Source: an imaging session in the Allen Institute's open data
# Paid and unpaid bursts leave different traces in motor cortex

In this session a mouse could earn water by raising the activity of one neuron in its motor cortex. It did not get better at the task, and it failed on 86% of trials in two long blocks. The failures show something that a well-performed session would hide.

The neuron that earned the water did so as part of an ensemble, which erupted for a few seconds at a time, apparently as the animal moved. Of 118 such bursts, 50 brought water and 68 did not. What cells outside the ensemble did next depended on the ending. One often became active for about five seconds after an unpaid burst, but rarely after a paid one. Another stayed quiet while the mouse drank, switched on as the next trial began, and stayed on for about eight seconds. Within half a millimetre of cortex, one set of cells accompanied the action and another reflected its aftermath.

## The circuit and the task

Layer 2/3 of primary motor cortex receives sensory and thalamic input, is richly interconnected, and drives the layer 5 cells that project to the brainstem and spinal cord. A brain-computer interface lets an experimenter decide which of these cells matters. In the published version of this task, mice raise the activity of the chosen neuron within tens of trials while most surrounding cells change little (Daie and colleagues, bioRxiv, 2026).

Here 40 hand-picked cells were followed about 19 times a second, 125 µm deep, near the top of layer 2/3. The mouse was a 19-week-old female carrying the red calcium indicator jRGECO1a, which in such lines labels mainly excitatory pyramidal neurons (Dana and colleagues, PLoS One, 2018). Her noradrenaline axons had been targeted with a green indicator, but no signal from them is available. Activity is given below as the percentage change from a cell's usual fluorescence.

The mouse sat head-fixed in a tube. Each trial began with a tone and with the water spout out of reach. Whenever the controlling cell grew brighter than a fixed threshold, the spout stepped closer. If it completed nine steps within ten seconds, a lick released water.

Two brief runs came first. One cell never moved the spout in ten trials, and another earned seven rewards in nine. That cell, with its threshold raised slightly, then controlled a 25-minute block that yielded 30 rewards in 139 trials. A new cell controlled a second block, which lasted 43 minutes and yielded 21 in 227. The mouse evidently knew the spout: she drank every time it arrived, typically after 0.3 s. How much earlier training she had is unknown.

## 1. Every reward came from an ensemble burst

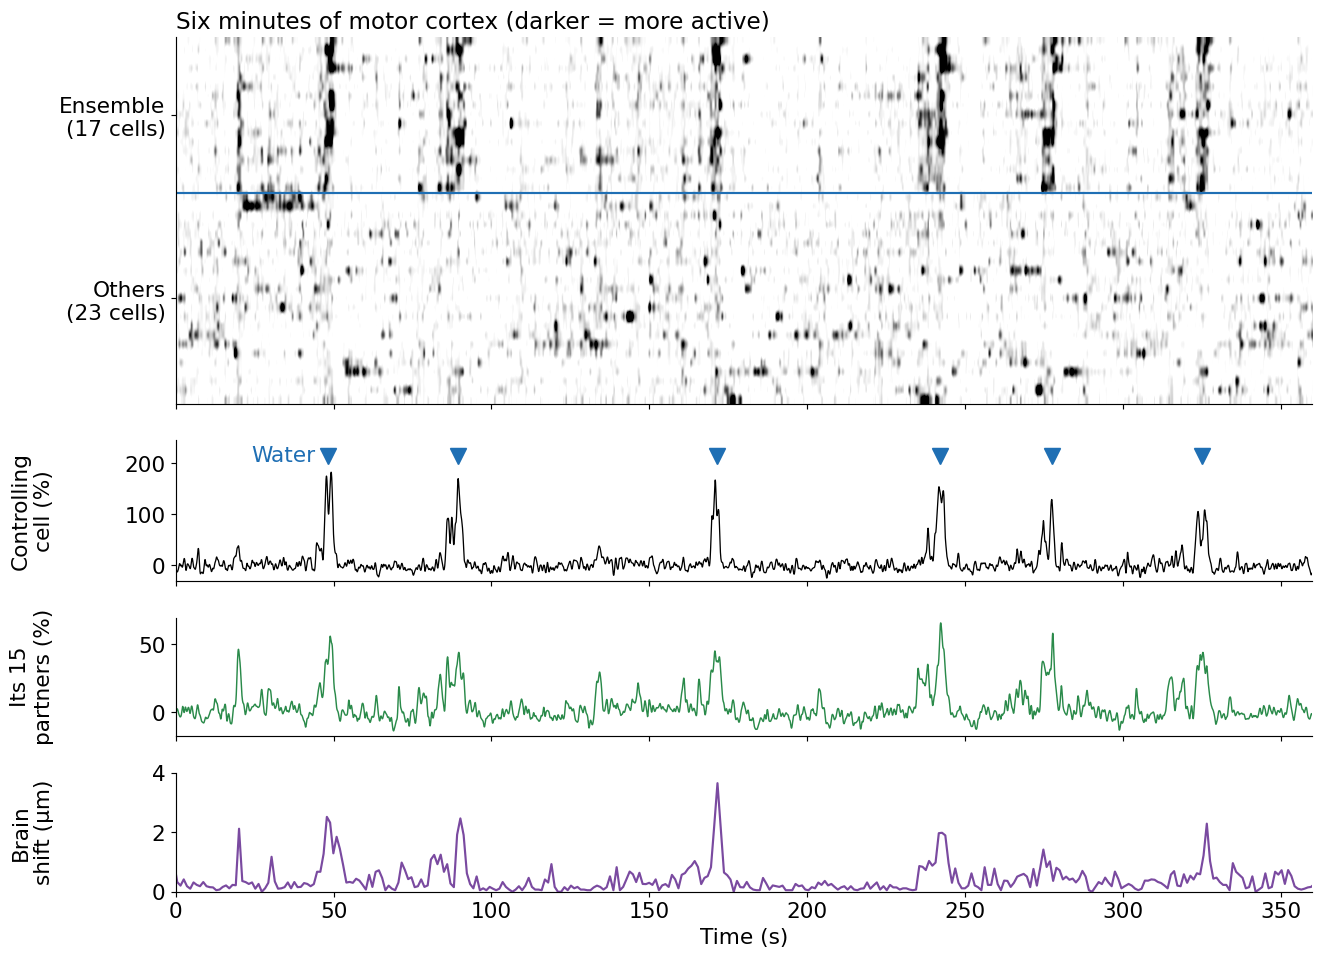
Seventeen of the 40 cells rose and fell together, and both blocks' controlling cells were among them. Pairs within this ensemble had a median correlation of 0.52 in the first block and 0.39 in the second, against 0.06 to 0.07 among the other 23 cells. The picture shows six minutes of the second block, in which each reward sits on a dark stripe through the ensemble.

Bursts, defined from the 15 members that did not control the spout in either block, lasted a median of 3.5 s. They came irregularly, with a median gap of 19 s and a longest gap of four minutes. They filled 12% of the time but contained about 80% of the spout's steps and all 51 rewards (one burst earned two). They typically began 2.9 s before the water, so drinking did not start them. Rewarded bursts lasted about twice as long as unrewarded ones and recruited a median of 15 to 16 of the 17 cells, against about eight.

Otherwise the cells were sparsely active. The median cell produced one or two clear calcium events a minute, typically 1.4 s long and 78% high; weaker firing would be missed. Between bursts only about 3% of cells were clearly active at any moment. Ensemble members placed 74% of their events inside bursts. The other cells placed 13% there, about what chance predicts.

A shared input that recruits a fixed set of cells, perhaps amplified by their connections with each other, is the likely cause. The proportion of 17 in 40 should not be generalised, because the cells appear to have been chosen as two contrasting groups.

## 2. Bursts come with signs of movement

There was no running wheel or video, but the brain shifts slightly in the skull when a mouse moves, and that shift was tracked about once a second. It reached a median of 1.7 µm during bursts, against 0.4 to 0.7 µm in quiet stretches of the same length. It was twice as large in rewarded bursts, which include drinking, as in unrewarded ones. Ensemble activity followed it with correlations of 0.55 and 0.60 in the two blocks, whereas time-shifted traces never exceeded 0.13.

Displacement alone is unlikely to have produced the signal. During bursts the ensemble brightened by about 30% on average, while the median outside cell gained only about 5%. In moments within bursts when the brain was nearly in place, the ensemble was still up by 22 to 24%. In the few moments when the brain shifted substantially outside a burst, it was up by less than 10%.

Nor did bursts need the spout. In 61 of the 68 unrewarded bursts the tongue never touched it, and in about a fifth it took no step at all.

Movement-related activity is widespread in the mouse brain and is strong in motor regions (Wang and colleagues, Nature Neuroscience, 2025). The simplest reading is that the mouse worked the interface by making some movement, and that the controlling cells happened to take part in it. Which body part moved is unknown, and the arousal that comes with movement could supply part of the drive.

## 3. Rewarded bursts run in a stable order

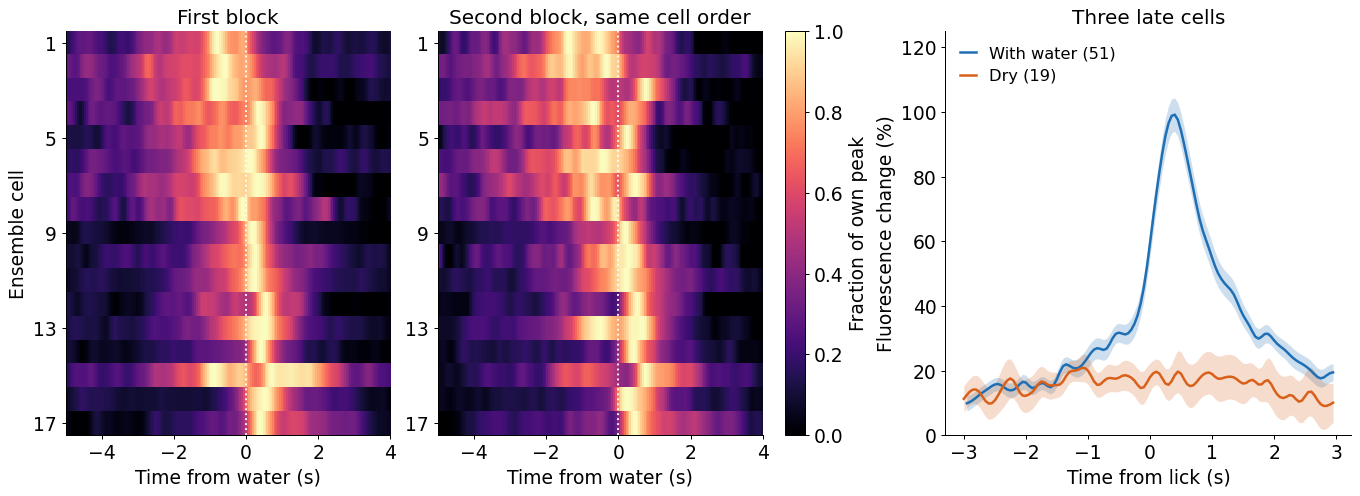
The ensemble's members did not all do the same thing. On average, eight early cells reached half their peak 1.5 to 3 s before the water. Others joined in the last second. The midpoints of the cells' activity spanned about 1.5 s, and their order in the first block predicted their order in the second (rank correlation 0.91). Unrewarded bursts did not follow this order (about 0.2 or less), so it belongs to the passage from approach to drinking.

Three late cells behaved like a separate stage. They idled near 20% during the spout's approach, jumped at the rewarded lick, and peaked at about 100% some 0.4 s later. They averaged 80% in the second after that lick, but only 18% after 19 licks that touched the spout and got nothing. Tongue contact alone therefore does not drive them.

Nor does the spout's arrival: on the 17 trials when the mouse was slowest, they waited for the lick. Their rise began too close to that moment to say whether they help launch drinking or respond to the water's delivery. The order as a whole probably reflects a chain of actions, from effort to drinking, with different cells tied to different links.

## 4. Cells outside the ensemble differ with how the burst ended

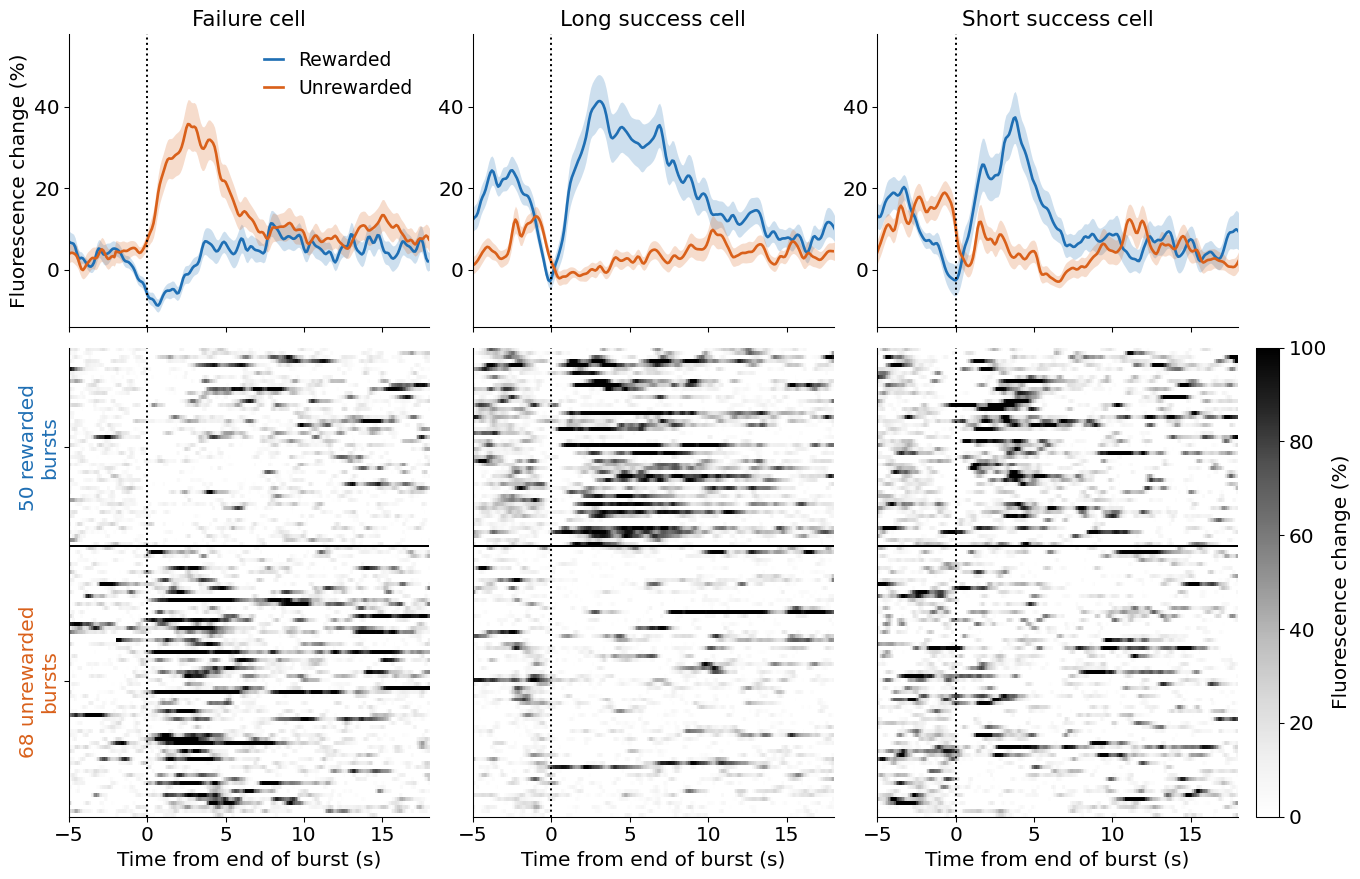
From one to five seconds after a burst, 13 of the 40 cells differed reliably according to whether it had earned water. Three were more active after success and ten after failure, although many of those ten were simply quietened by reward. The population pattern from one block identified the outcome of 81% of bursts in the other block, against 58% for always guessing failure. The general dimming that followed water gave 73% on its own. The picture shows the three strongest cells, named for when they were active, with averages above and one row per burst below.

**The failure cell** averaged 30% after unrewarded bursts and 1% after rewarded ones. It gave a clear response, above 20%, after 32 of 68 failures and only 3 of 50 successes. It rose within a second of the burst ending and stayed up for about five seconds. Burst size does not explain the difference: among bursts of similar height, the cell gave 41% after failure and nothing after success.

It did not mark a lost trial. When 220 trials ran out with no burst nearby, it stayed at 3%, whereas it reached 37% after unpaid bursts that ended with more than five seconds still left to win. Nor did it need a near miss: it gave 27% after bursts that never moved the spout, and 30% after those that did. Only 26 of its 72 sustained episodes followed an unpaid burst, although that is three times chance. It responded more after larger bursts (correlation about 0.3), and may simply fire when a movement stops, unless drinking suppresses it.

**The two success cells** averaged 33% and 27% after rewarded bursts, against 0% and 6% after unrewarded ones. One stayed above half its peak for about eight seconds and the other for about four. Each responded after a little over half of the successes, and they did so independently of one another (correlation 0.07). They are therefore unlikely to be two readouts of one global arousal signal. Neither was tied purely to the result, since both also reached about 20% in the two seconds before the water.

The long success cell had unexpected timing. It was nearly silent as drinking ended, then switched on abruptly when the spout withdrew and the next tone sounded, about 3.2 s after the water. It averaged 36% over the following seconds. The same tone after 313 failed trials left it at 3%. Even after 14 failures in which the spout had taken at least six of its nine steps and had to withdraw, it reached only 2%. Its response to the start of a trial depended on how the previous trial had ended.

All three cells kept their preference in both blocks, and kept it when burst size and brain displacement were taken into account. A weaker third success cell was less stable. It responded after 2 of 29 successes in the first block and 8 of 21 in the second.

Layer 2/3 pyramidal cells in motor cortex are known to report success and failure after skilled reaching (Levy and colleagues, Neuron, 2020). The responses here may be related, although they appeared without any improvement in performance. They far outlast a typical calcium event, so they probably reflect continued firing, perhaps held up by local or thalamic loops. In principle they could tell the circuit which recent activity is worth repeating.

That role is a guess, and plainer readings survive. The success cells may follow swallowing or a posture adopted after drinking. Contact with the spout had stopped by then in 46 of the 50 cases, but licking at the air would have gone unseen.

## 5. Reward quietens the cells that fill the pauses

Two cells outside the ensemble were busiest between bursts. One dimmed during bursts in both blocks, by 12 to 15 percentage points. The other did so only in the first block.

Both lay about 15 points below their averages as an unrewarded burst ended, and reward deepened the dip. Between 1.5 and 3.5 s after the water they were 21 and 27 points down, and they took 10 to 15 s to recover. In that early window, 15 of the 23 cells outside the ensemble were reliably dimmer than usual. The success cells rose out of this lull.

About six points of the dip appeared even in nearly silent cells, and only six cells fell reliably further. The shared part may come from surrounding nerve fibres or from changes in blood volume. The larger, slower dips suggest real inhibition or a withdrawal of excitation. Inhibitory cell types in motor cortex are known to respond to reward (Lee and colleagues, eLife, 2022), but none were identified here.

## 6. The tone reaches a few cells but rarely starts a burst

The start of a trial did register in this patch of cortex. On 146 quiet trial starts, with no burst and no spout to withdraw, 19 of the 40 cells brightened reliably within 0.6 s. Most gained only about 5%, partly by rebounding from a slight dimming of the whole field between trials, and only four rose reliably more than the field did. One of the two pause-filling cells gained 28%, and it kept responding throughout both blocks without habituating. It may be driven by the sound or by a small twitch that follows it.

The two controlling cells gained only 5% and 3%, while their thresholds lay at least 56% above rest. In the first block, tones that followed a failure were sometimes accompanied by a burst: 14 of 108, where chance predicts five. In the second block this link was absent, with 8 of 205 against an expected seven.

The cue and the means of earning water were thus both present locally, but the first seldom triggered the second. In mice that do learn, Daie and colleagues propose, activity that precedes the trial is rerouted towards the controlling cell. Here practice did not tie bursts more closely to the start of a trial: the link was about as weak late in the first block as early.

## 7. Changing the controlling cell left the ensemble as it was

When control passed to a new cell, the circuit did not clearly single it out. Relative to its partners, the new controller's burst activity changed by a factor of 1.13 (95% interval 0.93 to 1.35). The old controller, now irrelevant, changed by 1.06. Both lay well inside the range of the other members, 0.52 to 1.71. In rewarded bursts the new controller gained a factor of 1.23, but that is expected when its own activity decides which bursts are rewarded.

The wider structure also held. The pattern of correlations among all pairs of cells matched between blocks at 0.92.

One possible reason is that credit was hard to assign. The two controllers were correlated at 0.5 to 0.6, and every reward followed a burst of many cells. Each controller was still distinguishable: its activity above threshold predicted the spout's steps per trial with a correlation above 0.9, against 0.79 and 0.65 for its best partner in the two blocks. But the second block offered only 21 rewards from which to learn that difference.

## 8. The cells kept bursting while their signal faded

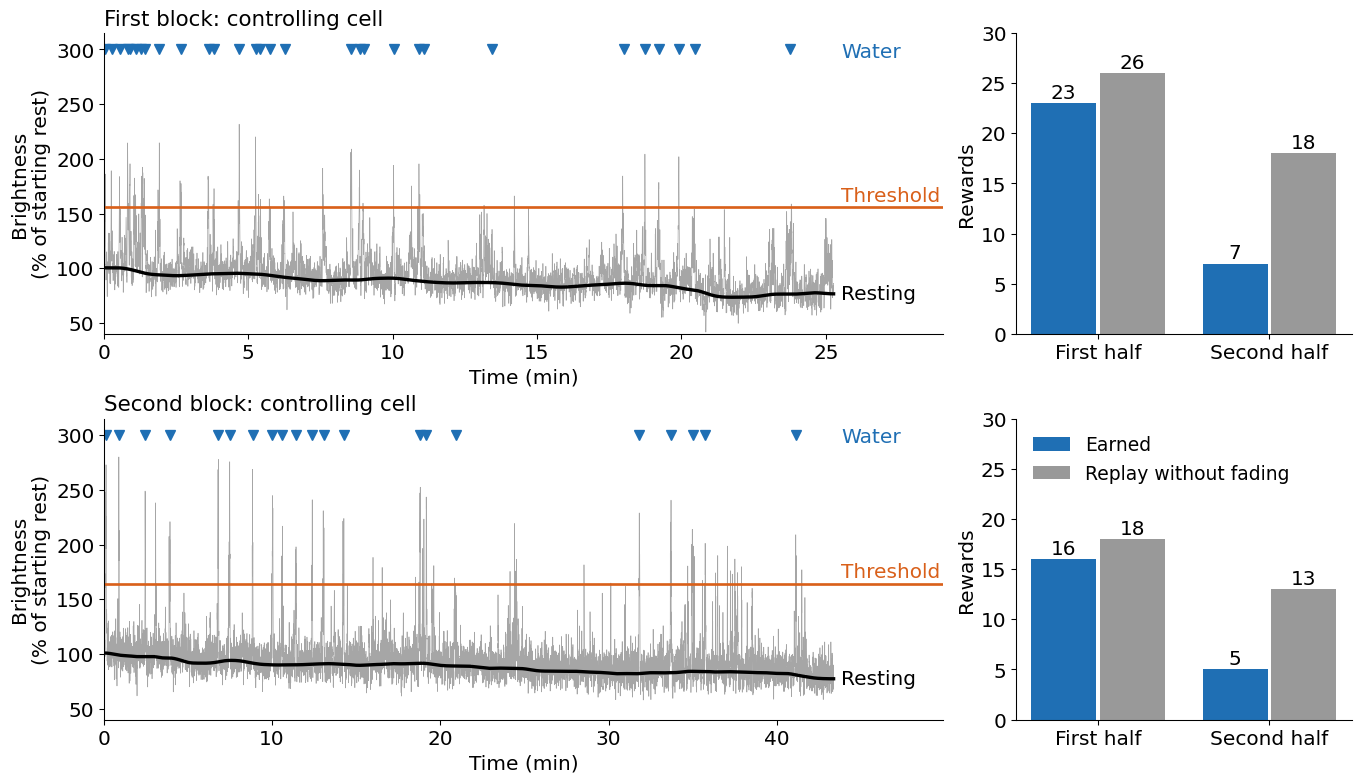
Performance fell within each block, from 33% to 10% of trials between the halves of the first, and from 14% to 4% in the second. This looks like a mouse giving up, but the ensemble changed much less than the score. Across both blocks, bursts fell from 67 in the first halves to 51 in the second halves, with no reliable decline in their relative height. The share that earned water fell from 57% to 24%.

The cells were growing dimmer while the threshold stayed fixed. Each controlling cell lost 23% of its resting brightness over its block, and the rest of the field faded too, through bleaching or a slow optical change. The first controller initially had to rise 56% above rest to move the spout, and by the end 102%. For the second, the requirement grew from 64% to 112%.

A simple replay of the controllers' recorded activity against their thresholds reproduces the outcome of 361 of the 366 trials. With the fading removed, the same activity would have earned roughly 26 to 31 rewards in the second halves instead of 12; the picture shows the higher estimate. That is still short of the replay's 44 in the first halves, so fading explains roughly half of the decline. It does not explain the earliest drop, from eight rewards in the first ten trials to 15 in the next 59.

Fatigue or satiety may account for the rest, and the replay cannot say how the mouse would have reacted to the extra water. Still, bursts that would once have paid no longer did, which may have undermined learning.

## What this session adds

In this one mouse, upper layer 2/3 held a stable ensemble, probably tied to movement, alongside cells that favoured the pauses and cells whose activity depended for several seconds on whether a burst had brought water. The strongest outcome signals rest on three neurons, and without a view of the body they cannot be separated from subtle movements. They suggest that activity right beside the cell that matters can distinguish success from failure, and yet performance need not improve when rewards are rare, shared among many cells and steadily harder to reach.

